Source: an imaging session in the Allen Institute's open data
# The eye picks the cells and running amplifies some scenes: the middle depths of one mouse's visual cortex

A mouse with its head fixed in front of a screen is often assumed to see the same thing whenever a picture is repeated. This mouse did not. It moved its eye sideways in steps of several degrees, sometimes holding the new position for half a minute, and its visual cortex was precise enough for that to matter. Two showings of a movie half an hour apart recruited the same neurons about as well as two showings minutes apart, provided the eye pointed the same way. With the eye displaced by 8° or more, over half of the resemblance was gone.

The mouse also ran a great deal, and running changed how much the circuit fired. Surprisingly, the effect depended on the scene. Running more than doubled activity during photographs and added almost nothing to the total during stripes that filled the screen.

## The circuit and the experiment

Primary visual cortex (V1) receives the retina's signals through the thalamus, mainly in layer 4, which passes them up to layers 2 and 3. Each excitatory neuron responds to a small part of the retinal image, its receptive field. Inhibitory neurons regulate these responses according to the surrounding image and the animal's state.

The cells described here are excitatory neurons 242 to 322 µm below the surface of V1, probably spanning lower layer 3 and the top of layer 4, in a male mouse aged 115 days. They expressed the calcium indicator GCaMP6s and were imaged in six planes, six times a second, for nearly an hour. Counting each neuron once left 1,566 cells, of which 1,217 had signals clear enough to use. "Activity" below means their calcium events, a proxy for bursts of spikes, with the glow of surrounding tissue removed. A value of 1 is the population's average while the mouse rested before a grey screen.

The mouse had no task. It saw drifting stripes (gratings), either across the whole screen or in a patch, for two seconds at a time with one-second grey gaps. It also saw small squares and photographs, both flashed three times a second, a 30-second movie repeated 30 times, and five minutes of grey. It ran for 35% of the time, typically at 43 cm/s.

Of the cells, 32% distinguished among full-screen gratings, 38% among patches, and 54% followed the movie repeatably. A quarter had a receptive field that the squares could map. Their events began about 90 ms after a square appeared and peaked near 200 ms.

## 1. Eye position decides which cells respond

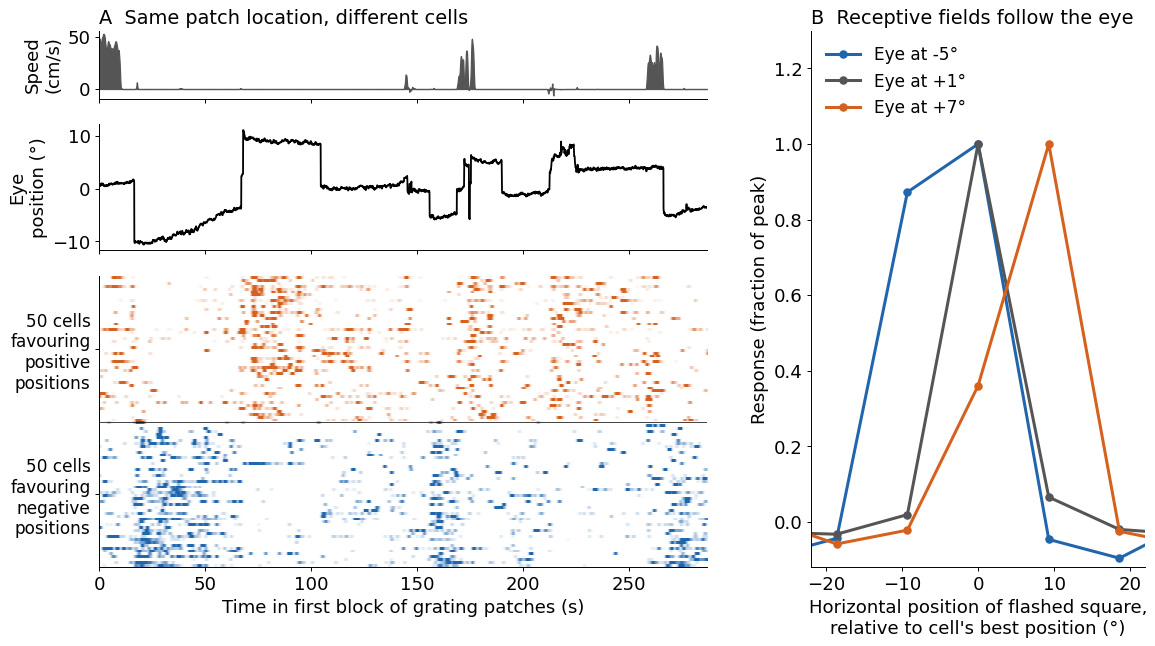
The eye ranged over about 13° horizontally, leaving out the extreme tenth of positions, and only about 4° vertically. It made 336 rapid jumps, or saccades, with a median size of 6°. They came eight times a minute during running and little more than once a minute at rest. These angles are approximate, being calibrated from the receptive-field shifts described next, assuming squares 9.3° wide.

Receptive fields travelled across the screen with the eye (panel B). Between the two outer eye positions shown, the average field moved by more than a whole square. Allowing for this shift improved the prediction of new responses in 84% of the 304 mapped cells, and it helped even when the mouse was still.

Panel A shows what this does to the population. The patch stays in one place, yet one group of cells falls silent and another takes over when the eye jumps. The two groups were chosen from a separate block about 35 minutes later, so their preferences are stable. In the resting mouse, the pattern of responses to the patch revealed eye position almost as a tracker would, correlating with it at 0.91 to 0.94 in a block not used to learn the relation.

Receptive fields are fixed to the retina, so a moving eye probably slides the patch's border across them, although the coarse maps did not predict which position each cell favoured. The patch appears to have been off-centre for these cells, which would heighten the effect. Full-screen gratings, which have no nearby border, revealed eye position only weakly (0.3 to 0.4, during running). A dedicated eye-position signal seems unnecessary. The cells' preferred eye positions recurred for the same second of the movie (correlation 0.28) but not across different scenes (0.01).

## 2. A few degrees change the code more than half an hour does

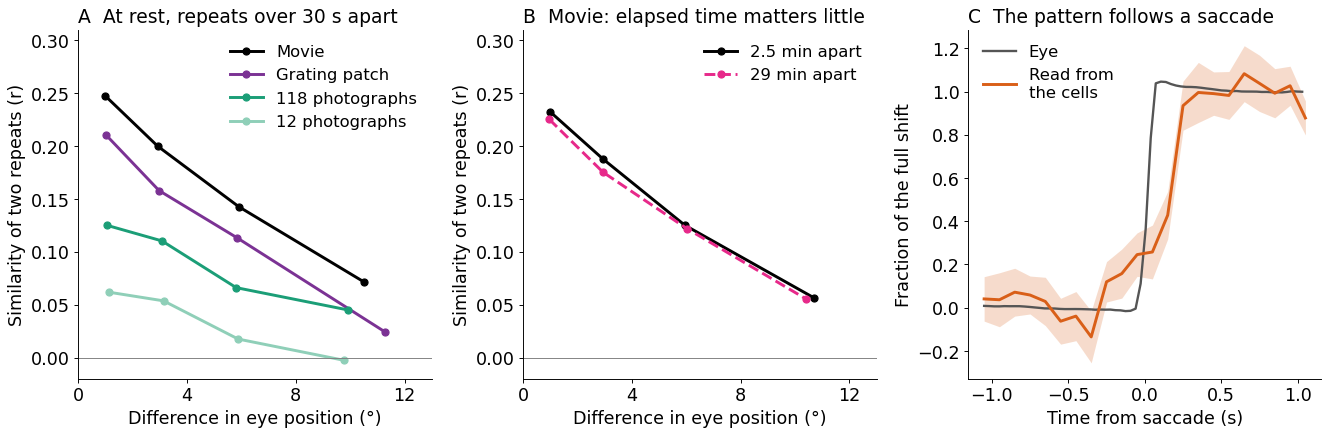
Similarity here is the correlation, across cells, between two single showings of the same stimulus, with each cell's response measured against its own mean and spread. In the resting mouse, two showings of the same second of movie had a similarity of 0.25 when eye positions agreed within 2°, and 0.07 when they differed by more than 8° (panel A). Unscaled responses, which the busiest cells dominate, fell from 0.50 to 0.24. For the patch, similarity fell from 0.21 to 0.02. It fell from about 0.12 to 0.04 for a set of 118 photographs, and from 0.06 to zero for 12 often-repeated ones. The decline survived matching pupil size, and it never appeared at this strength when the eye record was shifted in time.

Elapsed time did very little (panel B, which includes running). With the eye matched, movie repeats had a similarity of about 0.23 whether they were typically 2.5 or 29 minutes apart. The patch showed a larger loss between its two blocks, from 0.27 to 0.23.

The movie's content was still there to be read. One showing identified the corresponding second of another in 81% of cases when the eye matched, and in 35% when it was far off, against 3% by chance. Experience pooled over many showings and eye positions identified 96%. A downstream area could therefore cope, even with one average pattern for each scene.

Eye position is not the whole explanation of variability. Even with the eye matched, similarity was modest, and it dropped to 0.16 for the movie when the mouse ran in one showing and rested in the other. Responses to full-screen gratings also lost some similarity as the eye moved, from 0.37 to 0.27 at 4° to 8° during running, which no patch border can explain.

Other work has shown that V1's responses to movies drift over weeks (Marks and Goard, 2021), and that changes in arousal and running contribute to apparent drift (Sadeh and Clopath, 2022). This session says nothing about weeks. Within an hour, it shows a nearly stable circuit receiving a displaced image.

## 3. Running amplifies some scenes and not others

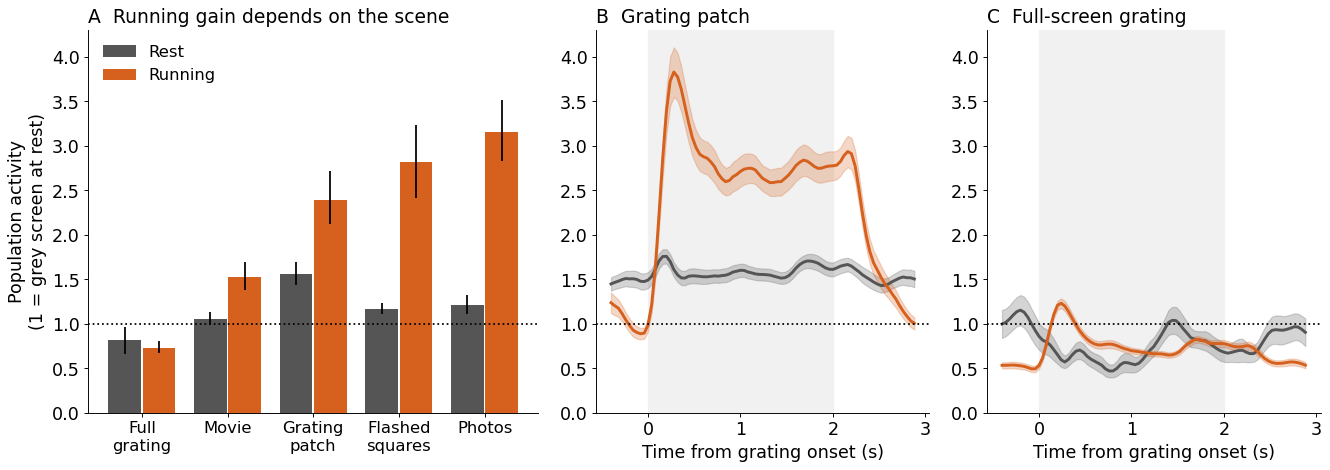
At rest, total activity changed rather little with what was on the screen, staying between 0.8 and 1.6 times the grey level. Running spread it over a fourfold range (panel A; lines are 95% intervals). Activity rose from 1.2 to 3.2 during photographs, from 1.2 to 2.8 during flashed squares, from 1.6 to 2.4 during patch blocks, and from 1.1 to 1.5 during the movie. During full-screen grating blocks it was 0.8 at rest and 0.7 while running. Running alone did not excite the population: in 48 seconds of running during brief grey pauses, activity was only 0.6.

In both halves of the session, photographs and squares were strongly amplified and full-screen gratings not at all. This also held with eye position matched and with saccades excluded. Movement of the brain is an unlikely cause, since the mouse ran just as fast during full-screen gratings and produced no extra events. Arousal as shown by the pupil did not substitute for running: in the resting mouse, a wider pupil went with equal or lower activity.

One rival explains part of the difference. Activity faded during long runs, and the longest runs took place during full-screen gratings. Yet at the same stage of a run, 5 to 30 seconds in, activity was 0.9 for full-screen gratings, 2.1 for patches and 3.1 for photographs.

That running strengthens V1's responses is well known (Niell and Stryker, 2010). Here the gain was greatest for briefly flashed stimuli. A plausible guess is that running boosts incoming excitation, and that the boost shows most when sustained inhibition has little time or reason to build up.

## 4. Large gratings quiet most cells, especially during running

Enlarging a stimulus often reduces a V1 neuron's response, an effect called surround suppression. While the stripes were on, this population's activity was 1.59 for the patch and 0.70 for the full screen at rest, a reduction of 56%. During running it was 2.82 and 0.80, a reduction of 72% (panels B and C). The change was visible within seconds. When the mouse ran straight through the switch from full-screen gratings to patches, activity jumped from about 1.0 in the last three trials to 4.4 in the next three.

The quiet population was highly informative. Only 3% of cells produced an event during a given full-screen grating, compared with 7% to 10% during a patch. The busiest tenth supplied about 60% of the activity, and during running the remainder fell to about a third of their grey-screen level. Even so, a single trial identified which of 12 directions was shown in 191 of 192 cases. The more active patch responses managed 81%, and did worst when the eye was far to one side. Full-screen motion also altered running speed according to its direction, but the cells identified direction in 29 of 30 resting trials too.

Running did reach the selected few. Tuned cells responded about 1.5 times as strongly to their preferred full-screen grating when the mouse ran, although the population total barely moved. Deeper cells favoured the patch more: suppression during running was 62% in the upper three planes and 77% in the lower three.

These results run against a report that locomotion weakens surround suppression (Ayaz and colleagues, 2013), which recorded spikes from deeper cells with well-centred stimuli. They fit the finding that running increases the responses of somatostatin-expressing inhibitory neurons to large stimuli, while with small stimuli it boosts the VIP neurons that inhibit them (Dipoppa and colleagues, 2018). Extra excitation would then meet extra inhibition when the screen is full, leaving only the best-matched cells to benefit. No inhibitory cells were recorded here, and the resting comparison has only 30 full-screen trials, mostly from one pause, so this remains an interpretation.

## 5. A flat average hides two groups taking turns

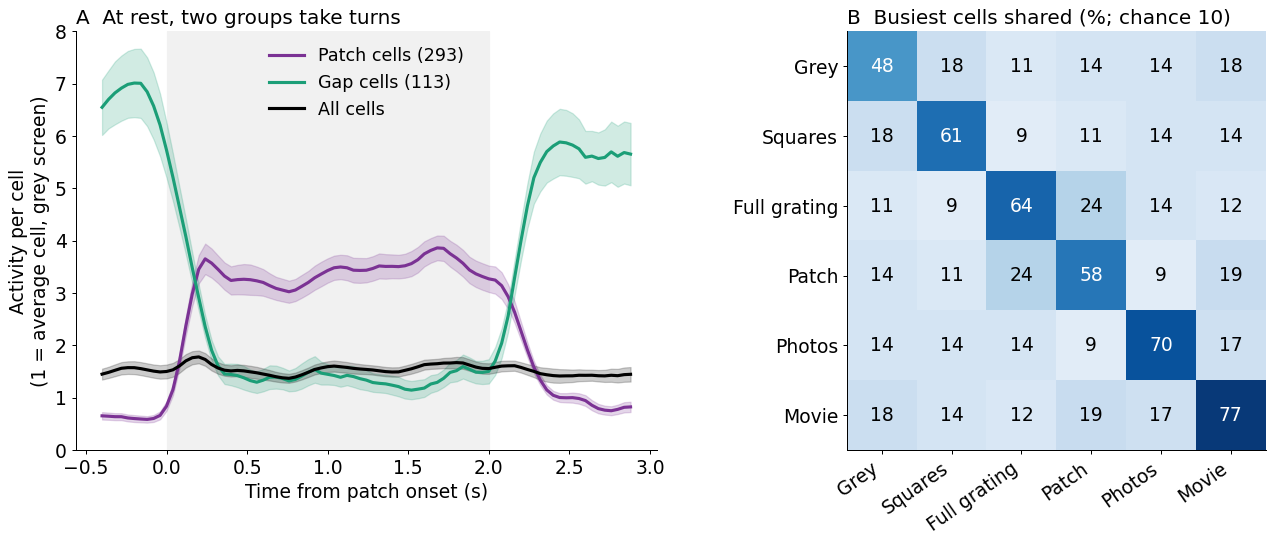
In the resting mouse, total activity barely registered whether the patch was present: 1.59 while it was on and 1.48 in the gaps. Underneath, two groups alternated (panel A, showing trials not used to select them). One group of 293 cells, 24% of the population, rose from 0.9 in the gaps to 3.4 during the patch. Another 113 cells, 9%, did the opposite, rising from 1.6 during the patch to 5.7 after it vanished. The handover took a few tenths of a second.

These gap cells were doing more than returning to their usual rate. On a prolonged grey screen their activity was only 1.6, and after a full-screen grating it was 1.7. They responded to the end of a local stimulus, and hardly cared which one: only 4% distinguished among the preceding gratings. Running raised the patch cells to 5.9 but left the gap cells near 5.3. That imbalance helps explain why the total follows the patch clearly only when the mouse runs.

One guess is rebound from inhibition that pools over all stripe directions, which would explain the lack of tuning. Yet full-screen gratings quieted these cells more deeply, to about 0.4, with no such overshoot. A local after-effect inherited from the retina or thalamus is at least as plausible. Either way, the circuit signals the patch's disappearance through its own set of neurons.

## 6. Each kind of scene has its own busy minority

Detectable firing was rare. The median cell produced 1.6 calcium transients a minute, and nine in ten cells lay between 0.7 and 3.5. Transients were unequal, with a cell's largest tenth carrying about a third of its activity. In an average half-second of the movie, 2.4% of cells were active. Even a cell that followed the movie typically fired at its best moment on only 27% of repeats. Single spikes often escape this indicator, so these figures describe strong firing.

No fixed elite did the work (panel B). The busiest tenth of cells for one kind of stimulus overlapped by 63%, on average, with the busiest tenth in another period of the same stimuli. The 12 and 118 photographs shared less, 42%. Between different kinds the overlap was 15%, close to the 10% expected by chance, and it was the same in resting periods alone. Patches and full-screen gratings, made of the same stripes, shared only 24%. Even the grey screen had its own favoured cells.

Cells also differed in when they contributed. During a preferred full-screen grating, the earliest tenth had delivered half their response by 0.55 seconds and the latest tenth only after 1.7 seconds. This order was moderately repeatable across trials (rank correlation 0.40).

A high firing threshold acting on selective inputs would produce such sparse, changing membership. It would also explain why a small displacement of the image replaces so many of the active cells.

## 7. The circuit accompanies movement and gives little warning of it

Before 35 starts from rest, the pupil was already widening. Its area was up 5% in the period from 1 to 0.3 seconds before the wheel moved, and 10% in the last 0.3 seconds. The neurons showed no slow build-up, and no consistent subset fired in advance. Activity did edge up to about 1.4 in the last 0.3 seconds, a lead too short to separate from the blur of imaging.

In all, activity climbed from 1.0 to 2.3 within a second of the start. It was halfway there by 0.2 seconds, about 0.2 seconds ahead of running speed and 0.4 seconds ahead of the pupil. The ten starts without a saccade produced as large a rise. One to two seconds after the mouse stopped, activity was back at 1.0, while the pupil remained about 40% larger than before runs. The gain thus behaves like a fast signal tied to movement, distinct from slowly fading arousal. Acetylcholine or input from motor-related areas are candidates that this recording cannot separate.

Saccades made at rest brought a brief rise in activity, from 1.2 to 1.9. During the movie, the population shifted halfway to the pattern appropriate for the new eye position about 0.2 seconds after the jump (second figure, panel C). That is roughly the delay of an ordinary visual response. There was no clear anticipation, although imaging at this rate blurs a lead of one or two tenths of a second. V1 is known to receive a non-visual saccade signal from the pulvinar, a thalamic nucleus (Miura and Scanziani, 2022). It may contribute to the brief rise, but the lasting change of cells is most simply explained by the new image on the retina.

## What this adds up to

In this one mouse, a small and changing minority of neurons described the retinal image with a precision of a few degrees, and did so stably for half an hour. Part of what looked like unreliability was the eye moving: matching its position raised the similarity of resting movie repeats from 0.17 to 0.25. Running strengthened responses within a fraction of a second, and the scene determined whether that meant much more activity overall or stronger responses from a very few cells. The inhibitory circuits proposed to explain this come from other work and were not observed here.

